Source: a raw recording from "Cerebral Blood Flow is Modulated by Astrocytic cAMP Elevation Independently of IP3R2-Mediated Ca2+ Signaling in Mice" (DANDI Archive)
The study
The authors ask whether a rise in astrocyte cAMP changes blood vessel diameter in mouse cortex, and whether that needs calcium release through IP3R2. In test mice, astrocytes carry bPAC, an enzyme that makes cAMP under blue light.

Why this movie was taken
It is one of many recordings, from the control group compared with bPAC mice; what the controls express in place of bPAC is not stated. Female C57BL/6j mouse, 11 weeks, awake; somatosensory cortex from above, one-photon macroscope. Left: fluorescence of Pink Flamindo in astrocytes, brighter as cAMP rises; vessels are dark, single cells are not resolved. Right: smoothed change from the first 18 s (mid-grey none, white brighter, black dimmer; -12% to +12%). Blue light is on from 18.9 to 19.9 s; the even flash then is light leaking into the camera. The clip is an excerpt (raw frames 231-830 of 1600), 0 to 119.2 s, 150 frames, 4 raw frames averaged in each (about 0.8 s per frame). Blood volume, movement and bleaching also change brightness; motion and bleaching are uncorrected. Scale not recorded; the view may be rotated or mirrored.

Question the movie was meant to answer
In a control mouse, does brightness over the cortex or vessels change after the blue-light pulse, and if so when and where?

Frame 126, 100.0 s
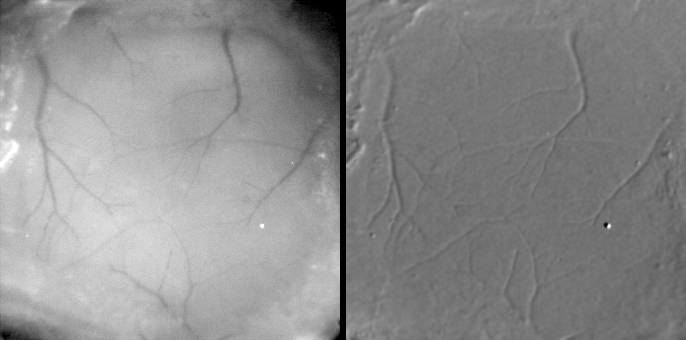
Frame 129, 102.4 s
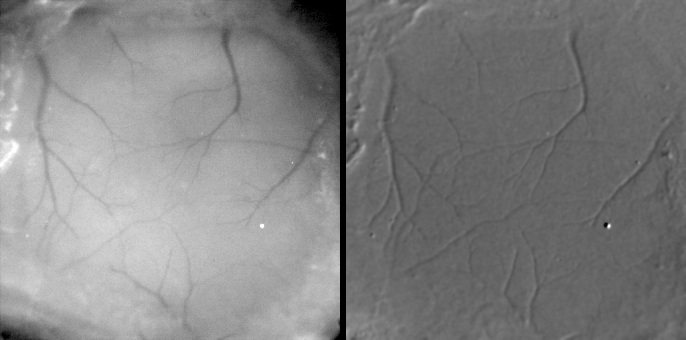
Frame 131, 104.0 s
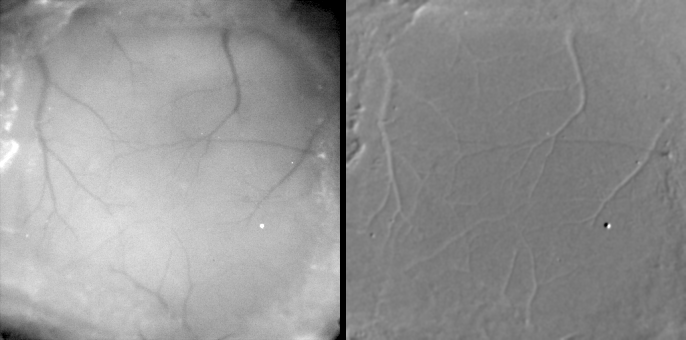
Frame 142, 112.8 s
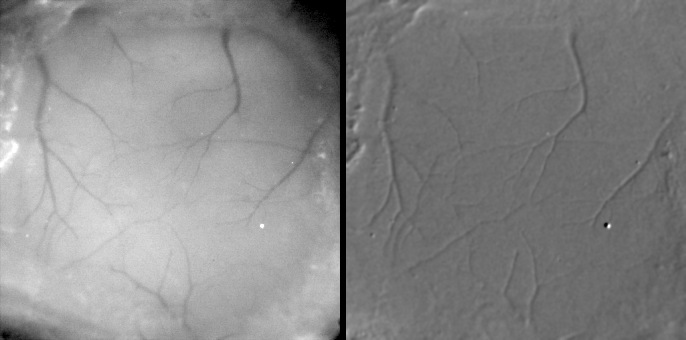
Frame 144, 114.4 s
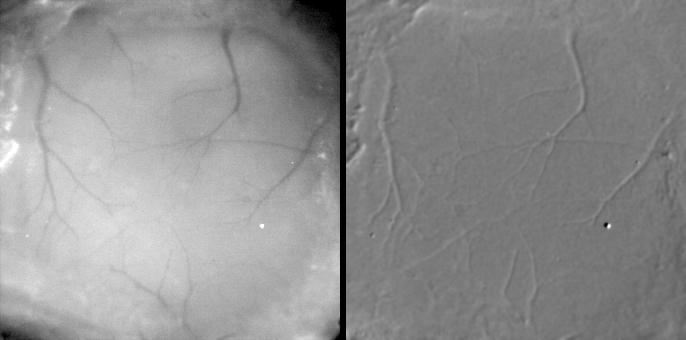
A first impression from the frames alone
The crossing vessel darkens while the trees lighten, as if it repeats their swing about two seconds later. Seen: at 104.0 and 114.4 s the crossing vessel is a dark line on the map while the trees are lighter; at 91-98 s it is a light line. The notes put it about two seconds behind the trees, with tissue about one second behind them. Established: a change in blood content or oxygenation reaches veins after arteries and capillaries. Inference: this vessel may be a draining vein, so resting fluctuations could classify vessels and give a transit delay without a tracer. Changed haemoglobin oxygenation could contribute as well as volume. A true opposite-phase response, such as being squeezed or receiving redistributed blood, is not excluded because a delay and an inversion look alike in a rhythm this quick.

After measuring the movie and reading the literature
One crossing brain-surface vessel pulses late
In one awake mouse, a thin vessel crossing the brain surface repeats the slow darkening and lightening of another thin vessel about 1.6 seconds late in both awake recordings, so it can look dark just when the large vessels look bright; whether it is an artery or a vein, and why it is late, was not tested.

Vessel type and cause come first because they could not be tested: there is no flow direction, second wavelength or behaviour record. What follows is about timing.

The first reader saw a thin vessel turn dark while large vessel trees turned light, and suspected a draining vein repeating their swing about two seconds late. The observation is real. After registration the crossing vessel fell by 0.5-0.6% at 102.4-104.0 s while the marginal trunk rose by about 1% at 104.0 s; fake paths beside it were flat and removing motion changed nothing. Averaging four frames treats all pixels alike and cannot delay one vessel.

The trunk is a poor clock: the crossing vessel matches it inverted 0.8 s early about as well as upright 1.6 s late. A second thin vessel, the diagonal at lower left, is a better one. It darkens first (101.6 s) and the crossing vessel follows with the same sign 1.6 s later over the recording (r = 0.80; surrogate maximum 0.62). The same pair gives r = 0.80 and 1.6 s in the other awake movie of this mouse. Of 11 traced vessels in this field, this is the only one late by more than 0.7 s relative to the trunk, in both halves of both movies.

Simple inversion does not fit the phase relative to the diagonal in this movie, which is far from half a cycle. But the delay law is not settled: relative to the trees the phase levels off near -105 degrees, and in the second movie the phase relative to the diagonal is irregular with low coherence.

In other awake mice, a vessel at least 1 s late in both halves was found in 2 of 3 (16130339, 16130241). In 16130323 the candidate was barely later than the tissue. These were chosen from lag maps of the same movies, so they are suggestive only. The anaesthetised movie had too little fluctuation.

The draining-vein reading is possible (about 30%) but not favoured. The tapering dark trees look like the veins, are not late, and brighten when this vessel darkens. A pale vessel passing across two trees looks more like an artery (about 45%). Against that, it became darker under anaesthesia while the diagonal faded, and the skew that resembles the diagonal's is absent in the second movie.

Seconds-long lags along pial arteries are published for anaesthetised rats (PMC12715225), and early emptying of draining veins for moving mice (PMC11931294). What remains is one vessel with a repeatable lag among near-synchronous neighbours. The source paper could not be read. Flow direction in this vessel, recorded with behaviour, would decide.

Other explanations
1. Draining vein delayed by transit (first reader), about 30%. For: late, same sign, darker under anaesthesia; tissue is also late, 0.7-0.9 s. Against: the tapering trees, probably the veins, are not late and have the opposite sign when it darkens.
2. Pure opposite phase, about 8%. Against: phase relative to the diagonal in this movie is -48, -57, -85, -93, -91 deg at 0.06-0.19 Hz (delays 1.3-2.2 s), far from 180; slow swings near 10 and 27 s are nearly in phase. For, or unresolved: relative to the trees the phase levels off near -105 deg (-113 to -121 in the second movie), which is neither a fixed delay nor an inversion; and in the second movie the phase relative to the diagonal is irregular (-18, -138, -125, -113, -81 deg) with low coherence (0.22-0.52), so the delay law was not reproduced there.
3. Other or mixed, about 15%, such as trees brightening when draining veins lose blood at movement onset, with a later rise in the crossing vessel. No behaviour record, so untested.
4. Motion, focus, flank or bleaching artefact, about 2%: fake paths flat, motion regression without effect, same vessel and lag in a second recording.
5. Blue light or cAMP: unlikely; swings precede the pulse and the mouse is a control.

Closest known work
NEAREST, PMC12715225 (opened, passages): anaesthetised rats; vasomotion driven by the arterial tree, a slow form travels through surface arteries, proximal-to-distal MCA lag 0.95 s on average, about 2 s along one branch and 3.19 s in examples. Same: seconds-long lag between pial vessels near 0.1 Hz. Left as new: one vessel with a repeatable lag among near-synchronous neighbours, awake mouse, single fluorescence channel.
PMC11931294 (opened, passages): awake mice; draining veins lose haemoglobin at locomotion onset before pial arteries gain it. Same: bright veins beside a darkening artery is expected. Differs: triggered on locomotion.
PMC12361817 (opened, passages): awake mouse laser speckle; vasomotion-band activity reaches veins 0.33 +/- 0.58 s after arterial walls. Differs: regions pooled by class.
PMC11023696 (opened, passages): vessel 'shadow' in astrocyte fluorescence reports vasomotion; regions nearly in phase. No single late vessel in the passages read.
PMC7481125 (abstract only): retrograde dilation of pial arteries. PMC5544736 (abstract only): Pink Flamindo peaks 567/590 nm.

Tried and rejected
Timing from the unregistered change map (contains a shift of about 1 px). Propagation along the crossing vessel: bins gave 1.37, 1.66, 1.32, 1.64, 1.90 s, not monotonic and contaminated where it crosses the trees; no travelling wave claimed. Artery/vein typing from anaesthetised depth: inconclusive, some paths snapped to a neighbour. Two candidates from the lag maps failed when traced: the upper one in 16130241 (r = 0.26) and the lower ones in 16130323 and 16130339 (0.59 and 0.67 s). Corrected after checking: the late vessel of 16130339 peaks at 1.27 s, not 0.8 s. Failed or partial scripts: checks. The remaining 1000 raw frames were not available.

